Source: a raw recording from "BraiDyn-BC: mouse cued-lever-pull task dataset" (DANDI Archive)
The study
25 water-restricted, head-fixed mice learned over 15 sessions to pull a lever with the right forelimb within 1 s of a tone and hold it for water. The collection links cortex-wide activity to movement and to behavioural change during learning.

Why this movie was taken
It is one excerpt of many, not chosen for its content: training day 6, male VGluT1-Cre::Ai162 mouse, 183 days old, awake. GCaMP6s in excitatory neurons is imaged through intact skull; it reports population calcium, not single cells. Olfactory bulbs top, visual cortex bottom, left hemisphere left. Left panel: blue-excited fluorescence, fixed contrast, gamma 0.8. Right panel: blue minus violet dF/F (reduces blood-flow signals; some remain on vessels), relative to each pixel's 25th percentile in this clip, -5.4% (black) to +22.8% (white). Clip 0 to 59.4 s, 199 frames, each averaging 9 raw frames (about 0.3 s), so faster changes are blurred. Spatial scale not recorded. Tones (0.2 s, all missed, no water): 3.8, 8.3, 13.2, 19.7, 23.8, 32.9, 46.4, 51.2, 56.1 s. Lever pulls: 0.2, 14.5, 16.2, 28.0, 29.4, 36.7, 38.7, 41.5, 42.2-42.4 s. No licks detected; body movement came from a load sensor.

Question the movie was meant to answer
Where and when does dorsal cortical activity change, and does it relate to tones, lever pulls or body movement?

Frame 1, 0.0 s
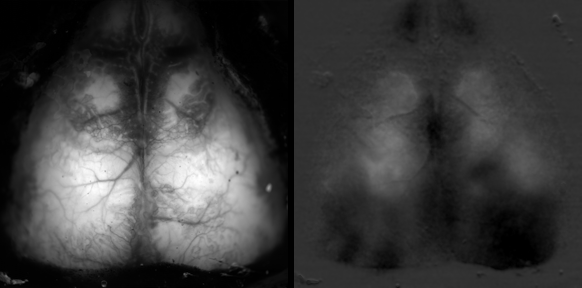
The dorsal cortex of this awake mouse is a set of linked areas: frontal motor cortex, somatosensory cortex behind and lateral to it, retrosplenial cortex along the midline and visual cortex at the back. Excitatory neurons carry GCaMP6s, which brightens when spiking lets calcium in and fades over roughly a second, so each spot reports pooled activity of cell bodies and neuropil. Thalamic input and callosal and other corticocortical axons normally couple these areas, while arousal and movement shift their activity together. The experiment asks whether tones, right-forelimb pulls or body movement drive these shifts at an early-to-middle stage of learning.

The cortex is already unevenly active. Calcium is moderately raised in both frontal motor areas, in left sensorimotor cortex, probably including limb regions, and in a more lateral right somatosensory territory. Visual cortex, especially on the right, and midline retrosplenial cortex sit near or below their low reference level, which means relatively quiet, not silent. No tone has sounded yet, but a pull at 0.2 s falls within this frame's averaging window. The stronger left medial signal would suit right-limb control, yet without earlier frames it could equally be preparatory, posture-related or spontaneous activity.

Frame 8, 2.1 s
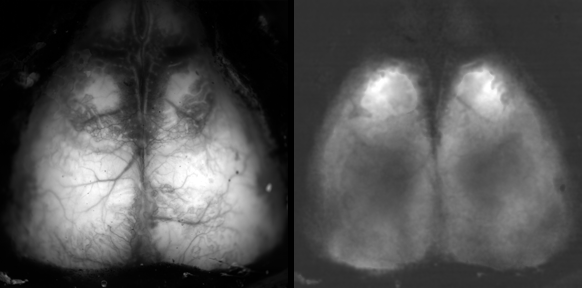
Limb-related and left visual cortex rise around the opening pull, then excitatory populations in both frontal motor cortices fire together in a strong burst. Central, probably hindlimb and trunk, cortex climbs to about +7% on the left and +4% on the right by 0.6 s, just after the 0.2 s pull, and is below reference by 1.2 s, as expected of brief limb or postural feedback. Visual cortex rises with it, more strongly on the left, and the left side outlasts it. By 1.5 s a bilateral band from frontal to lateral somatosensory cortex is active. Frontal calcium then jumps from about +8% to +20% within one frame, and retrosplenial cortex follows the same rise. By 2.1 s posterior cortex has risen too, while central cortex lags.

No tone has sounded and no new pull is recorded, so the burst is neither a cue response nor an obvious lever command. The load sensor averages only 0.5 over 0-2 s, half the session mean, so gross body movement is a poor explanation; facial movement or internal drive fits better. The symmetry suggests callosal coupling or shared thalamic or arousal drive. Vessels and uneven skull clarity sharpen the frontal patches' borders, so these need not be area boundaries.

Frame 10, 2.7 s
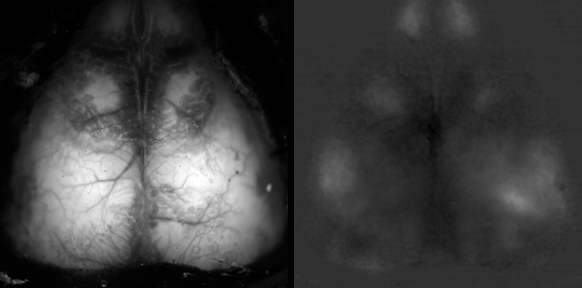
The cortex switches from a widespread rise to a few local sensory hot spots. Frontal motor calcium drops sharply by 2.4 s and is nearly back to reference by 2.7 s, while retrosplenial and visual signals also sink. Both olfactory bulbs switch on together by 2.4 s and stay active. A right lateral-posterior focus, probably at the edge of whisker somatosensory cortex, appears at 2.4 s and sharpens; a weaker left lateral patch persists as its surroundings quieten.

Sniffing and whisking are coupled in rodents by shared brainstem circuits (PMC4887653), so a bout of exploratory breathing with whisker movement could drive this combination, but neither was recorded here. The bulb signal probably comes from mitral and tufted cells. No tone or pull falls in this interval.

The frontal burst loses more than half its size in 0.3 s, which is quick for GCaMP6s. The uncorrected fluorescence falls just as fast, though, the brain does not visibly shift, and haemoglobin changes lag calcium by over half a second (PMC5648115). A brief synchronous volley that stops abruptly is therefore likelier than blood-flow or motion residue.

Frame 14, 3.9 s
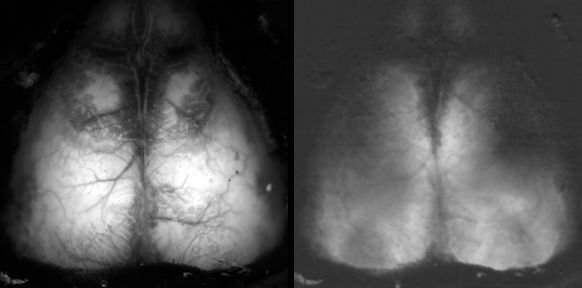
The cortex shifts from local sensory activity to a midline network, then to a broad posterior surge around the first tone. By 3.0 s retrosplenial cortex and medial frontal cortex, probably secondary motor and cingulate areas, rise together in both hemispheres, while anterolateral, probably face-related, sensorimotor cortex drops below reference. The olfactory bulbs fade, consistent with the suspected sniffing bout ending, but the right lateral-posterior focus persists. Small visual-cortex patches on both sides stay low through 3.6 s.

By 3.9 s, just after the tone at 3.8 s, calcium jumps to about +16% along the midline and +10% across visual and posterolateral cortex, largely filling in those patches. The medial rise began before the sound, so the tone cannot have started it; it may have amplified it through auditory input or arousal. A small sound-evoked movement is another candidate, since tones can trigger whisks that are hard to tell from spontaneous ones (PMC13326863). The uncorrected fluorescence jumps as much, and the brain shifts by less than a tenth of a pixel, so brain motion adds almost nothing. No pull follows, so this surge is not accompanied by the trained action.

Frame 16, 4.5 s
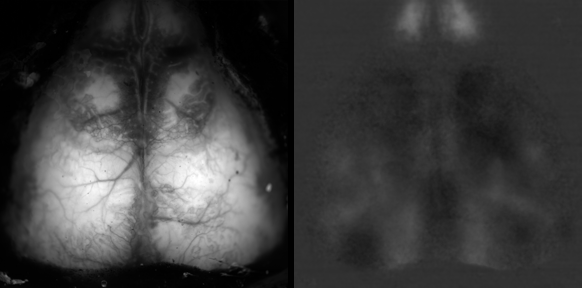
The widespread activity around the first tone collapses while both olfactory bulbs switch on again. Medial frontal and midline calcium falls steeply by 4.2 s. By 4.5 s frontal motor cortex, right sensorimotor cortex and retrosplenial cortex sit near or below reference. The bulbs brighten together at 4.2 s and further at 4.5 s, repeating the pairing of bulb rise and cortical fall seen at 2.4-2.7 s. The load sensor averages 1.4 over 4-6 s, up from 0.8, so the bulbs probably rise with a bout of body movement and sniffing. It may be an orienting response to the tone, but the earlier bulb episode had no tone, so a spontaneous bout fits too.

What remains is weak and roughly symmetrical: strips between retrosplenial and primary visual cortex, probably medial visual areas, and oblique bands at the visual-somatosensory border, clearest on the right. The low visual patches re-emerge, so their filling at 3.9 s was brief. The fall is equally fast in the uncorrected fluorescence, which points to a short synchronous volley rather than an offset added by motion or correction. No sustained motor activity or pull follows this missed tone.

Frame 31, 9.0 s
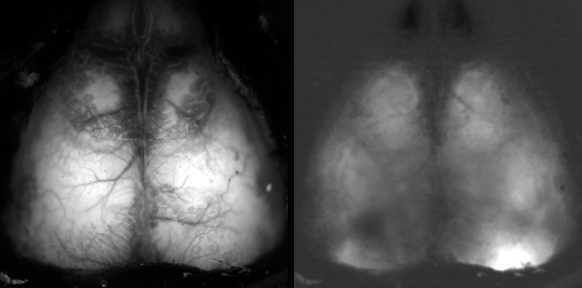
Visual cortex becomes the strongest site of activity, on a background of motor and sensory areas switching on and off. The bulbs first climb to about +9% at 5.4 s, while the load sensor averages 1.4, and fade as it drops to 0.3 over 6-8 s, so they appear to follow a movement bout. With the bulbs still active, anterolateral frontal and left-biased sensorimotor cortex rise by 6.0 s as visual cortex drops. Most of the cortex then falls below reference by 6.6 s. This bulb-frontal overlap weakens my earlier pairing of bulb rise with cortical fall.

By 7.5 s the bulbs have gone quiet, anterolateral, perhaps orofacial, motor cortex is active again at about +12% although the body is still, and a right posterior visual focus stands out. It grows to +19% by 8.4 s with a weaker left partner. Because it was present before the 8.3 s tone, the sound did not start it; visual input, eye movement or spontaneous activity could. Its persistence and spread suggest real calcium.

By 9.0 s medial frontal cortices and lateral, probably whisker or face, somatosensory cortex, stronger on the right, have risen. This could be a tone or arousal response, or facial movement. No pull follows.

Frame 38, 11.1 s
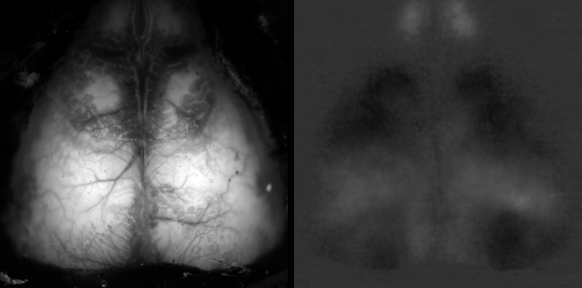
Frontal motor and lateral somatosensory cortices reach a joint bilateral peak, then activity retreats to a posterior band while the olfactory bulbs switch on. Lateral, probably whisker or face, somatosensory cortex is strong by 9.3 s, and frontal calcium peaks at 9.6 s while central, probably limb-related, cortex stays lower. That peak comes 1.3 s after the tone, past the 1 s response window, and no pull follows. Facial movement or arousal therefore explains it better than a forelimb command.

By 10.2 s frontal activity has collapsed and the bulbs have risen, but lateral somatosensory and right visual cortex outlast it. Body load averages 1.0 over 10-12 s, so the bulbs again come on as the animal moves. The somatosensory signal then extends medially, and visual cortex falls, left before right. By 11.1 s weak oblique bands remain near the somatosensory-visual border, with frontal and visual areas below reference. The bulbs-plus-oblique-band pairing recalls 4.5 s, perhaps through sniffing and whisking, although the rest of the cortical map matches only loosely. Bulb rise and frontal fall coincide again, but the overlap at 6.0 s shows the link is not fixed.

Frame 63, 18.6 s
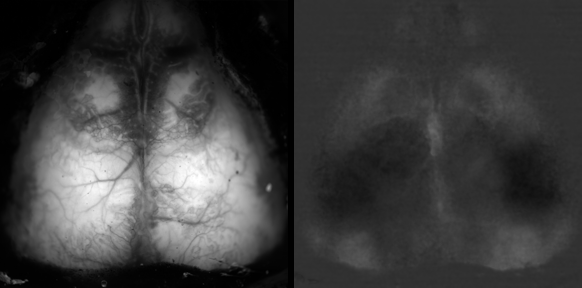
The cortex passes from a visual surge into a long active state spanning two lever pulls, in which frontal and central activity alternate, then settles. Visual cortex on both sides reaches +18 to +20% by 12.3 s, before the 13.2 s tone, so the tone did not start it. Body load is low (0.3 over 12-14 s), so eye movement, visual input or internal drive is likelier than gross movement. By 13.5 s anterolateral frontal cortex and both bulbs are high, while visual activity persists, right more than left.

Frontal activity therefore precedes the 14.5 s pull, which came too late for reward. Paired central cortex, probably hindlimb and trunk, then jumps from about +2% to +6.5% at 14.7 s. It rises again after the 16.2 s pull to about +7% at 16.8 s, as anterolateral frontal cortex dips below reference. Limb or postural feedback would fit both, but the second rise is slightly larger on the right, so there is no distinct contralateral forelimb focus.

The bulbs reach about +11% at 16.8 s, during a spell of movement (load 1.2, then 0.8). By 18.6 s they, lateral cortex and load (0.3) have quietened together, fitting an ended sniff-whisk bout. The bulbs stay on through frontal highs and lows, which further undercuts my earlier bulb-frontal opposition. The lingering midline streak follows the sagittal sinus, so it is probably mostly blood-flow residue.

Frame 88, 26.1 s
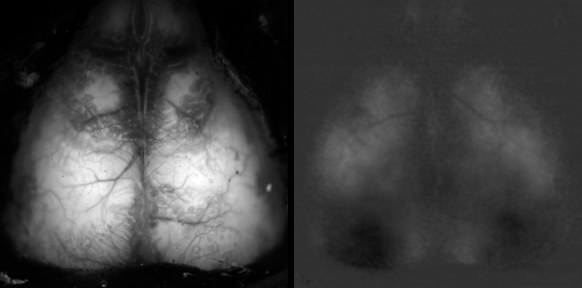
Frontal motor and lateral sensorimotor cortices enter a sustained, symmetrical active state without a lever pull, then hand over to visual cortex. The midline leads: retrosplenial calcium is already at about +7% at 19.5 s, essentially before the 19.7 s tone. Frontal calcium then jumps from about +3% to +9.5% at 19.8 s and peaks near +11% at 20.1 s, within the response window. A tone contribution is possible, but the midline lead fits a spontaneous state change, and earlier tones gave no consistent frontal jump. Retrosplenial activity has dropped by 21.0 s, while the frontal-sensorimotor band persists, weakening slowly to about 24 s. The load sensor stays at 0.3 from 18 to 26 s, so gross body movement does not sustain this band; facial movement or arousal could. With no pull, it is not specific to the trained action.

The bulbs sit at or slightly below reference throughout, matching the stillness, so active frontal cortex does not require them.

Visual cortex, raised on the right from about 20.1 s, surges bilaterally by 24.9 s (about +19% right, +10% left) as frontal activity fades. The 23.8 s tone may have amplified this, as may eye movement or visual input. By 26.1 s visual cortex is below reference, and a weaker frontal-sensorimotor band remains.

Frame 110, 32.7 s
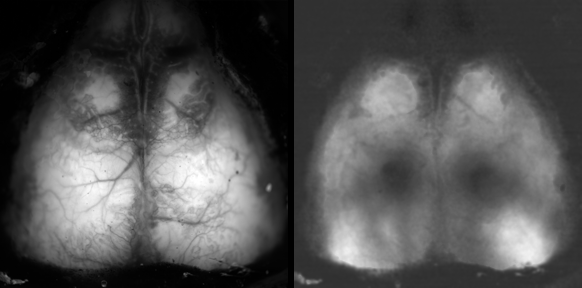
Frontal motor cortex activates around a self-initiated pull, then central somatosensory cortex takes over around a second one. Both anterolateral frontal areas are already at +5 to +7% from 27.0 s and jump to about +17% at 28.2 s, just after the 28.0 s pull, with central cortex at +5%. The early rise may be preparation, but the peak follows movement onset, and similar frontal activity has occurred without pulls. Both areas are near reference by 28.8 s.

Central, probably hindlimb and trunk, cortex rises again from 29.1 s, just before the 29.4 s pull, and peaks near +10.5% at 29.7 s on both sides, with frontal cortex at reference and the bulbs on. Body load averages 1.0 over 28-30 s after about ten seconds of stillness, so central and bulb activity accompany real movement, with limb feedback or postural adjustment the likeliest cause. Neither phase is clearly left-dominant, so whole-body movement fits better than an isolated right-forelimb signal.

Activity then shrinks to weak midline, including retrosplenial, cortex, and central somatosensory cortex falls below reference by 31.5 s. Visual cortex recovers first, by 32.1 s, and frontal cortex jumps from about +2% to +13% at 32.7 s while central areas stay low. The 32.9 s tone leaves too little time to explain this; arousal or facial movement could.

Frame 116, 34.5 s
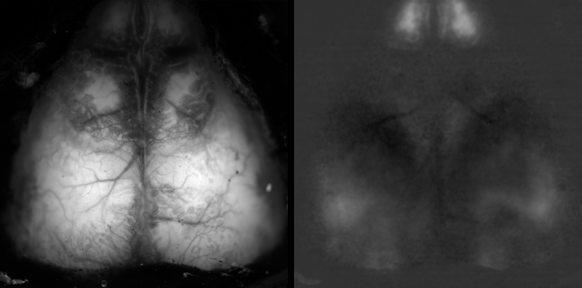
Frontal and visual cortex hand over to somatosensory cortex and the olfactory bulbs, ending with weak lateral-posterior activity. The frontal-visual surge is still strong at 33.0 s, then falls sharply by 33.3 s. It began before the 32.9 s tone and barely grows afterwards, so the sound may have affected its ending but did not start it. Central, probably limb-related, cortex recovers from its trough as the surge falls and is mildly active on both sides by 33.6 s, when the bulbs switch on.

Somatosensory activity then shifts toward lateral and posterior, probably whisker, territory. By 34.5 s frontal and central cortex are at or below reference, while weak lateral-posterior bands remain and the bulbs are brighter. Bulbs with lateral-posterior bands also appeared at 4.5 and 11.1 s, but the rest of the cortical map matches those moments only loosely. A shared sniff-whisk component is therefore likelier than one fixed cortex-wide state, although neither behaviour was recorded. Faint frontal activity overlaps the bulbs until 34.2 s, so the two are not strictly opposed. No pull follows; the flickering midline streak is probably sinus residue.

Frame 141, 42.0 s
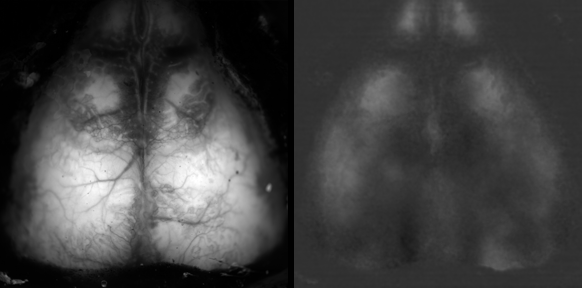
A deep, bilateral quiet state gives way to three self-initiated pulls, and the cortex does not repeat one fixed sequence around them. Frontal and central cortex fall to about -4 to -5% at 35.1-35.4 s while the bulbs stay on and body load averages 1.0, so bulb activity and probable sniffing do not need an active sensorimotor cortex. By 36.0 s paired central, probably hindlimb and trunk, areas have recovered to about +3%, before the 36.7 s pull, and they reach about +7% at 36.9 s, just after it. Frontal cortex stays near reference throughout, so this pull has no frontal burst. Limb feedback or a postural adjustment fits.

Both anterolateral frontal areas jump to about +11% at 38.4 s, immediately before the 38.7 s pull. By 39.0 s they are near reference while central cortex holds at +7%, so this pull follows the frontal-then-central order, although central cortex was already active at 37-38 s. Frontal cortex rises to +10% at 40.5 s without a pull, falls to reference at 41.1 s, and returns at 41.4 s with the 41.5 s pull, remaining through 42.0 s with only weak central activity. Frontal timing therefore varies between pulls.

The lateral sensory signal is left-biased at 42.0 s, which could include right-limb input, but its spread suggests face or whisker movement too. The bulbs are active through most of the interval, so frontal activity does not exclude theirs.

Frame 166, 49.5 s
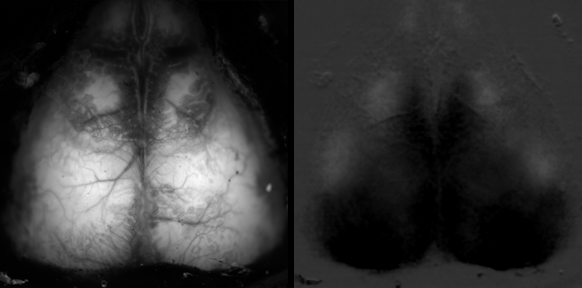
Excitatory activity moves from frontal to central cortex across the last pull, then swings into a posterior surge and a deep trough. Both frontal areas burst to about +17% at 42.3 s, during the 42.2-42.4 s pull, and are below reference by 43.2 s. Paired central, probably limb and trunk, cortex peaks between them at 42.9 s with the bulbs strong. A sharper left patch (about +13%, against +10% on the right) would suit right-limb feedback, but both sides respond and body load averages 1.2, so whole-body movement contributes.

Anterolateral frontal cortex is active again by 44.1 s without a pull, while visual cortex sinks to the bottom of the display range at 44.7 s. Medial frontal and retrosplenial cortex take over by 45.3-45.6 s as anterolateral sensorimotor cortex quietens.

Right visual cortex reaches +9% by 45.9 s, before the 46.4 s tone, and the bilateral visual surge to about +15% or more comes only at 47.7 s, 1.3 s after it. The sound did not start the rise; arousal or visual input could strengthen it. Frontal and midline cortex join at 48.0 s, making activity nearly cortex-wide, with no pull. By 49.5 s visual and midline cortex plunge to the display limit, sparing anterolateral frontal and lateral, probably whisker, cortex. Quieting is likely, but a blood-volume change, which follows calcium by about 0.6-1.5 s (PMC5648115), may deepen the trough.

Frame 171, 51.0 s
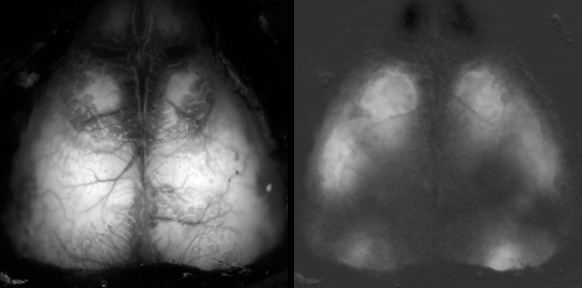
Frontal motor and lateral somatosensory cortex re-enter a joint, bilateral active state, while visual cortex recovers with a focus on each side. The deep posterior trough largely lifts by 49.8 s. A rebound this fast is easier to explain by neurons resuming firing than by a slow blood-volume change, so it supports real quieting at 49.5 s, although the trough's full depth lies beyond the display range.

By 50.1 s a paired oblique band, from central to posterior-lateral somatosensory cortex, is still low between active frontal areas and recovering visual cortex. This local, symmetrical dip probably reflects real quieting, perhaps reduced limb, trunk and whisker input. It fades as activity extends from frontal into lateral, probably face or whisker, cortex by 50.7 s, then strengthens at 51.0 s, with the posterior visual focus stronger on the right.

The build-up precedes the 51.2 s tone, no pull accompanies it, and body load is only 0.3 over 50-52 s, so arousal or facial movement is likelier than gross body movement. The bulbs fall below reference meanwhile, so active frontal-lateral cortex does not require the suspected sniffing.

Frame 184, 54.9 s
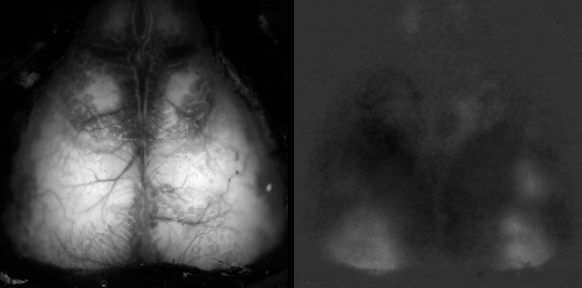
The cortex runs the frontal-then-central sequence without a lever pull. The frontal-lateral state does not grow at 51.3 s, just after the 51.2 s tone, and is fading by 51.6 s, so the sound does not visibly boost it. Both frontal areas rise again at 52.8 s, 1.6 s after the tone, now with retrosplenial cortex, while a right visual patch stays low.

By 53.7 s medial frontal cortex has dropped below reference and visual cortex has fallen into a deep bilateral trough. At 54.0-54.3 s paired central, probably limb or trunk, patches stand out, larger on the right, as the bulbs peak. No pull is recorded, but body load averages 1.0 over 54-56 s, up from 0.5, so posture or limb movement that did not work the lever is a likely source. The pattern weakens a purely right-limb reading of the left-biased patch at 42.9 s. These patches reach only about +3 to +6%, weaker than after most pulls, and an internally generated sequence is not excluded.

The central patches are gone by 54.9 s and the bulbs have faded. Visual cortex has rebounded on both sides, left first, and a right lateral-posterior, probably whisker, focus has appeared, all before the 56.1 s tone.

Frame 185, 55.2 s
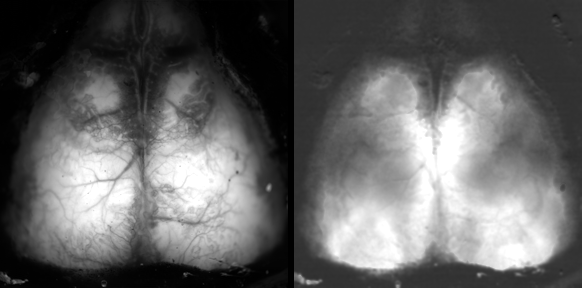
Excitatory populations across nearly the whole dorsal cortex surge together within one 0.3 s step, most strongly along the midline. Medial frontal and anterior retrosplenial cortex go from near or below reference to the top of the display range, visual cortex climbs further on both sides to about +20%, and frontal motor cortex joins at about +13%. Lateral somatosensory cortex rises less, and the bulbs stay near reference, so this is not a uniform brightness offset.

No pull is recorded and the next tone is 0.9 s away, so neither explains the surge. Body load averages 1.0 over 54-56 s, so an arousal shift with ordinary body movement, recruiting midline and visual networks through shared thalamic or neuromodulatory drive, is plausible. The uncorrected fluorescence rises as much as the corrected signal, and the brain moves by only a tenth of a pixel, which could account for well under 1%, so the surge is mainly real calcium. Large, brief epileptiform flashes occur in some GCaMP6 mouse lines (PMC5604087), and one 0.3 s frame cannot exclude such an event here.

The pattern closely matches the 3.9 s surge, so its occurrence here without a tone weakens my suggestion that sound amplified that one.

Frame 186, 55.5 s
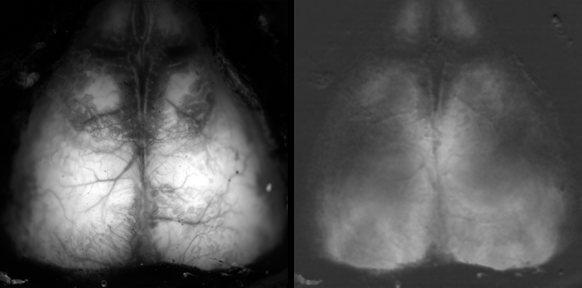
The midline-visual surge collapses within one 0.3 s step as both olfactory bulbs begin to rise. Medial frontal and retrosplenial cortex fall from the top of the display range to roughly half of it, and visual cortex drops similarly on both sides to about +9%. All stay clearly above reference, while lateral sensorimotor cortex falls to about +5%. GCaMP6s usually takes longer to lose half its signal, but the brain's tiny displacement is unchanged between these two moments and the uncorrected fluorescence falls equally, so motion does not explain the drop. Blood-volume changes are slower than this. A brief, synchronous volley that has already ended, leaving decaying calcium, fits best.

The bulbs rise while the cortex falls, so a shared brightness offset cannot explain both; a new sniff with the body movement registered in this period is plausible, but breathing was not recorded. No pull occurs, and the 56.1 s tone is still to come. The same surge-then-bulb order appeared at 3.9-4.2 s, so that bulb rise need not have been orienting to the tone.

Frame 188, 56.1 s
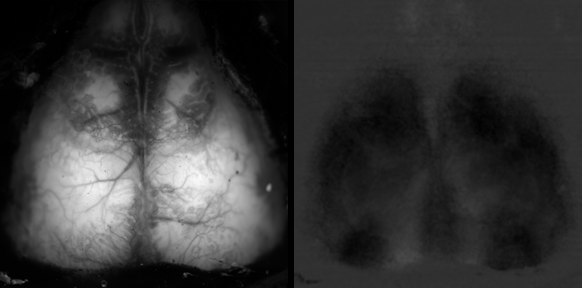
Excitatory activity drains from the dorsal cortex and leaves a broad, symmetrical trough. Frontal motor and lateral somatosensory cortex drop below reference first, by 55.8 s, while midline and medial visual areas hold a weak signal. By 56.1 s the trough includes retrosplenial cortex and is deep in paired lateral visual patches; only strips between retrosplenial and primary visual cortex, probably medial visual areas, stay near reference. The bulbs fade too, consistent with a brief sniff ending.

The fall began before the 56.1 s tone, so the sound did not start it. Withdrawal of arousal or thalamic drive could quiet these areas together. The uncorrected fluorescence sinks about 2 percentage points deeper than the corrected signal, as expected if vessels dilate after the surge; the correction removes most of this, but some may remain and deepen the trough. The local visual patches and spared strips argue against a purely uniform offset, and they partly recall the 4.5 s state, which also followed a surge.

The signal remaining at 55.5 s is gone within 0.6 s, as calcium clears from a volley that is not renewed.

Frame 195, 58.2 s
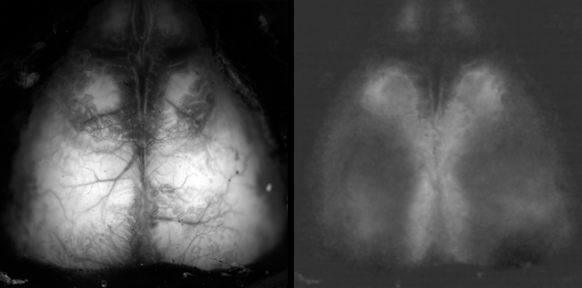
Activity passes from posterior-lateral sensory cortex to frontal cortex and then to a midline network after the last missed tone. Central and oblique somatosensory bands lift out of the trough by 56.4 s. By 56.7 s the bulbs are on and a right lateral-posterior focus is strong, with a weaker left partner. This comes 0.6 s after the tone, so auditory input or a tone-triggered whisk may contribute, but a very similar pattern at 2.7 s had no preceding tone. I called the focus probably whisker cortex; neighbouring auditory or higher visual areas are also possible.

By 57.0 s anterolateral frontal cortex activates on both sides while retrosplenial cortex falls deeply, and the frontal burst peaks near +15% at 57.3 s, 1.2 s after the tone. No pull follows, so facial movement or arousal fits better than a forelimb command.

Medial frontal and retrosplenial cortex then surge together at 58.2 s, reaching +8 to +10% within one frame as the bulbs fade. The same midline areas led at 3.0 s, although the rest of the map differs. The low right visual patch argues against a uniform offset, and the uncorrected fluorescence jumps equally without a measurable brain shift, so this is probably real midline activity.

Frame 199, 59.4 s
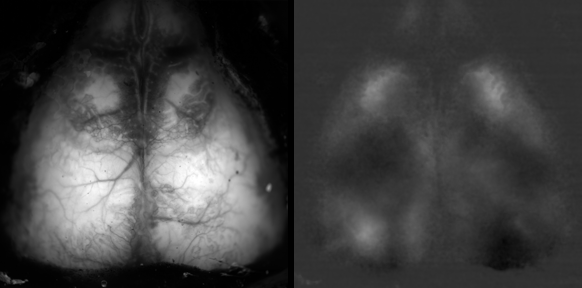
The midline network shuts down, the two visual cortices diverge, and frontal motor cortex then reactivates. Medial frontal and retrosplenial calcium falls steeply by 58.5 s, and medial frontal cortex is below reference by 58.8 s, another brief volley rather than sustained firing. The right lateral-posterior focus outlasts it, then weakens.

A left visual focus appears at 58.8 s, is strong at 59.1 s and persists, while right visual cortex stays in a deep trough. This asymmetry argues against purely shared arousal or a global offset. Lateralised visual input or an eye movement could explain it.

By 59.4 s both anterolateral frontal areas are strong, central sensorimotor cortex is low, more so on the left, and the bulbs have faded. With no pull recorded, body load at 0.5 over 58-60 s and the last tone over 3 s earlier, facial movement or internal drive is likelier. Across this clip, frontal activity accompanies some pulls but is not specific to them, central somatosensory cortex rises on both sides around most pulls, and no tone evokes a consistent response. The bulbs, and more weakly central and lateral somatosensory cortex, are higher in 2 s periods with more body movement, whereas frontal cortex is not.

